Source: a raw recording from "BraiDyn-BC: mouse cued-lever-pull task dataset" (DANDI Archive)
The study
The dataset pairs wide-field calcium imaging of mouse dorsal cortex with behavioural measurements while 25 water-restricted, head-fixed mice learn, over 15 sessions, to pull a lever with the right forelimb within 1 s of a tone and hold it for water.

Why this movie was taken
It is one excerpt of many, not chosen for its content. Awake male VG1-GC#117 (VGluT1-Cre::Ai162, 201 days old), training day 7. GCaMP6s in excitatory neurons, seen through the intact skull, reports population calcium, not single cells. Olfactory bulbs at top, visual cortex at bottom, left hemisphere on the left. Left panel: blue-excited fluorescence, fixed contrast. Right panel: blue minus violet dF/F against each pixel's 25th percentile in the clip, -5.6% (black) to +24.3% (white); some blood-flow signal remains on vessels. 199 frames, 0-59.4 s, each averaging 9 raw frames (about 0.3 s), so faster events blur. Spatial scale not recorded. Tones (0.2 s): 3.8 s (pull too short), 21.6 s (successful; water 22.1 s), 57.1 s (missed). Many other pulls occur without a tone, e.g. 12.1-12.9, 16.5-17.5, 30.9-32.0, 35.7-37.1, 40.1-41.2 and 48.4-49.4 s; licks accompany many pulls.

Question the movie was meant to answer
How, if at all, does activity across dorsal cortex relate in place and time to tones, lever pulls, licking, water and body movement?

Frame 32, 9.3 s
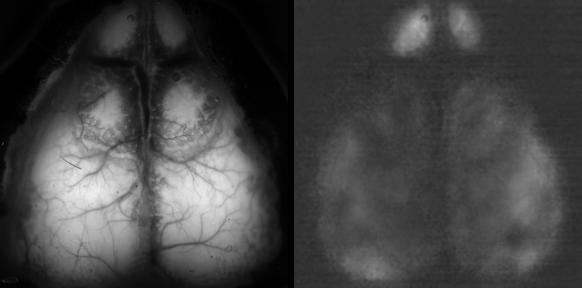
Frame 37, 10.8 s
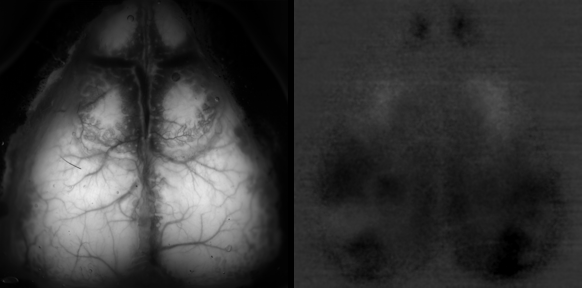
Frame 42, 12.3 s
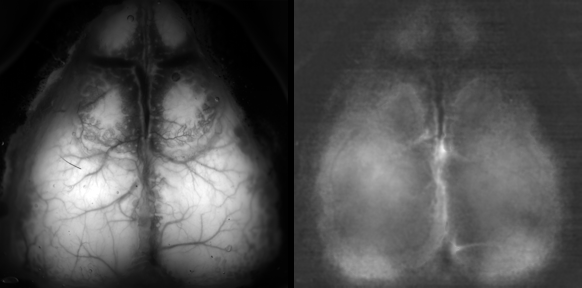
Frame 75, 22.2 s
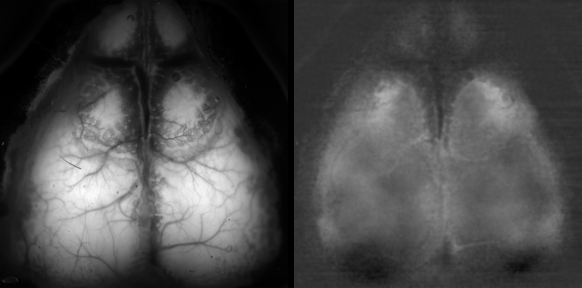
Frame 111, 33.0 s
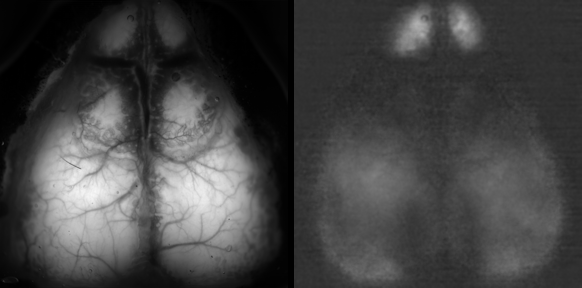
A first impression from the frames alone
Lick-free lever pulls leave anterolateral frontal cortex nearly quiet while medial somatosensory-parietal cortex stays strongly active. Seen: in both lick-free pulling episodes (for example 6.6, 8.4, 42.3 and 44.1 s) the two medial islands are among the brightest cortex, while anterolateral frontal cortex has fallen close to baseline. Pulls with licks light the frontal area at 4.8, 16.8, 22.2 and 49.2 s. Established: anterior lateral and tongue-jaw motor cortex takes part in licking. Inference: much of the frontal signal in this lever task may be orofacial or action-initiation activity rather than a forelimb command. The lick-free pulls are short and follow earlier pulls, so adaptation or low effort could also explain the quiet.

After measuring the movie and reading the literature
Frontal cortex quiets while parietal cortex follows movement
In two episodes when this mouse kept moving after a licked lever pull, the front of its cortex went quiet within about two seconds while a more central region stayed active with the body movement, but one movie cannot tell whether the quiet came from the end of licking or from the action already being under way.

The test that would settle the interpretation, bout-opening pulls matched for load with the jaw seen, cannot be run on these clips. A general rule that frontal activity is transient while parietal activity lasts was tested and failed: it held in 5 of 12 long episodes across six movies. What follows is confined mainly to this movie.

The pattern itself is real. In both lick-free stretches, anterolateral frontal cortex averaged 2.4% and 2.2% while the medial somatosensory-parietal islands averaged about 17.5%; blue fluorescence alone shows the same. Frame averaging and slow indicator decay could hide brief frontal responses, but not produce low frontal beside high parietal signal.

None of the eight lick-free pulls opens a bout. Each stretch follows a licked pull whose frontal peak (20.7% and 11.9%) is decaying. Seven ordinary licked bouts are equally quiet 1.8-3.0 s after onset (median 0.1%, against 1.7% and 3.4%), so frontal quiet is not special to these pulls. What is special is prolonged parietal activity, 18% against 2-9%, together with prolonged body movement. Parietal signal correlates with the load sensor in six of six movies (0.76-0.94), though much of the cortex does so too; frontal correlations are 0.12-0.59. But licking has also stopped by then in ordinary bouts, so the end of licking and the end of an initiation transient remain confounded.

Evidence for a licking share: late frontal activity was kept in five of six long episodes with continuing licks and was low in five of six almost without them. In the same mouse at rest, two clean bout-opening lick-free pulls reached only 3.3% and 0.8%, against 10.9-16.7% for four licked pulls, and licking without pulling raised frontal cortex to 10.8%. Evidence against: five of five bout-opening lick-free pulls in another mouse came with 6.7-15.9% frontal activity, frontal rises also occurred without recorded licks or pulls, and adding licks did not improve a regression. The rest contrast also shrinks when measured as a rise or in a more caudal region.

My commitment, about 60%, is that frontal activity here is raised at bout start and while licking lasts, parietal activity follows the moving body, and late small pulls add nothing measurable. The cause is untested. The source paper already reports quick recovery of secondary motor cortex and longer primary motor and somatosensory activity after pulls, and ALM units favouring licking over pulling are published (PMC10255067). Only the lick-free split is left as new, on few events. Matched bout-opening pulls across all sessions, with jaw position from the face video, would decide it.

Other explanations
1. Frontal signal mainly orofacial/lick-related (first reader's leaning), about 25%. For: late in long PAR episodes, ALF kept at least half its early peak in 5 of 6 with continuing licks (one borderline, 0.50), but fell in 4 of 6 nearly without licks and stayed low throughout in a fifth. At rest, lick-free bout-opening pulls at 33.5 and 52.9 s had ALF maxima 3.3 and 0.8 against 10.9-16.7 for four licked pulls (a third, at 0.9 s, max 5.9, starts too near the clip edge to call first). Licking without pulling raised ALF from 2.0 to 10.8. Against: dropping licks did not reduce held-out R2 for ALF (0.32 without, 0.28 with). ALF rose with no recorded pull or lick at 14.4-15.3 s at rest (7.8) and at 21.0 s in the main movie (6.5, before the tone), and before lick contact at 48.0 s (13.7). In rec_16131099, 5 of 5 first-in-bout lick-free pulls had ALF maxima 6.7-15.9, and a lick-free pull at 40.6 s reached 17.1; in that movie ALF also fell (ratio 0.38) during a long licked pull. As a rise over the pre-pull level, the rest contrast is smaller (3.8, 2.7 against 4.9-11.8) and overlaps in the most caudal ROI (8.6, 6.3 against 7.4-15.8). The spout sensor misses jaw movement.
2. Adaptation or low effort, about 10%. Fits the main movie, not the bout-opening pulls at rest; force not available.
3. Artefact: under 3%.
4. Global arousal or movement signal rather than a regional PAR signal: cannot be excluded from load correlations, but does not explain low ALF beside high PAR.

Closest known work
Nearest: PMC12307678 (opened, passages): same dataset, fast MOs recovery against longer MOp/SSp activity after pulls. Left as new: only the lick-free split, and the comparison with body load, in six one-minute clips.
PMC10255067 (opened, passages): single units in mouse premotor ALM during spontaneous licking and forelimb pulling; more units respond to licking than pulling, many to both (Table 2: 31 excitatory units lick-enhanced and pull-suppressed, 96 enhanced in both). Differs: units, not wide-field; no bouts.
PMC8285666 (opened, passages): wide-field imaging of delayed licking; tongue-jaw motor cortex and ALM rise toward licking, and broad delay activation is ascribed largely to preparatory movements. No lever.
PMC9671502 (opened, passages): wide-field imaging of self-initiated lever pulls with licks and paw movements tracked; no lick-free contrast in the passages read.
PMC6859494 (abstract only): tongue-jaw motor cortex encodes licking direction.

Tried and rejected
Blood-flow correction: rejected by blue-only traces. Averaging and excerpting: 0.3 s frames and slow GCaMP6s decay blur onsets and stretch decays, so they could hide brief frontal responses to 0.1 s pulls but would not create low ALF beside sustained high PAR; the 25th-percentile baseline sets the zero of each clip, but ALF and PAR were both near zero before the bouts. One-minute excerpts limit counts and could make the pattern look more regular than it is. A general transient rule: rejected (5 of 12 episodes). Lick regressor: no held-out gain, but the model is weak (R2 0.28), with collinear events and 2 s load means. First-in-bout matching within the main movie: impossible. ROIs in other mice placed by eye, no atlas. Eight literature searches found no lick-split wide-field lever-pull maps; they cover titles and abstracts of open papers only.

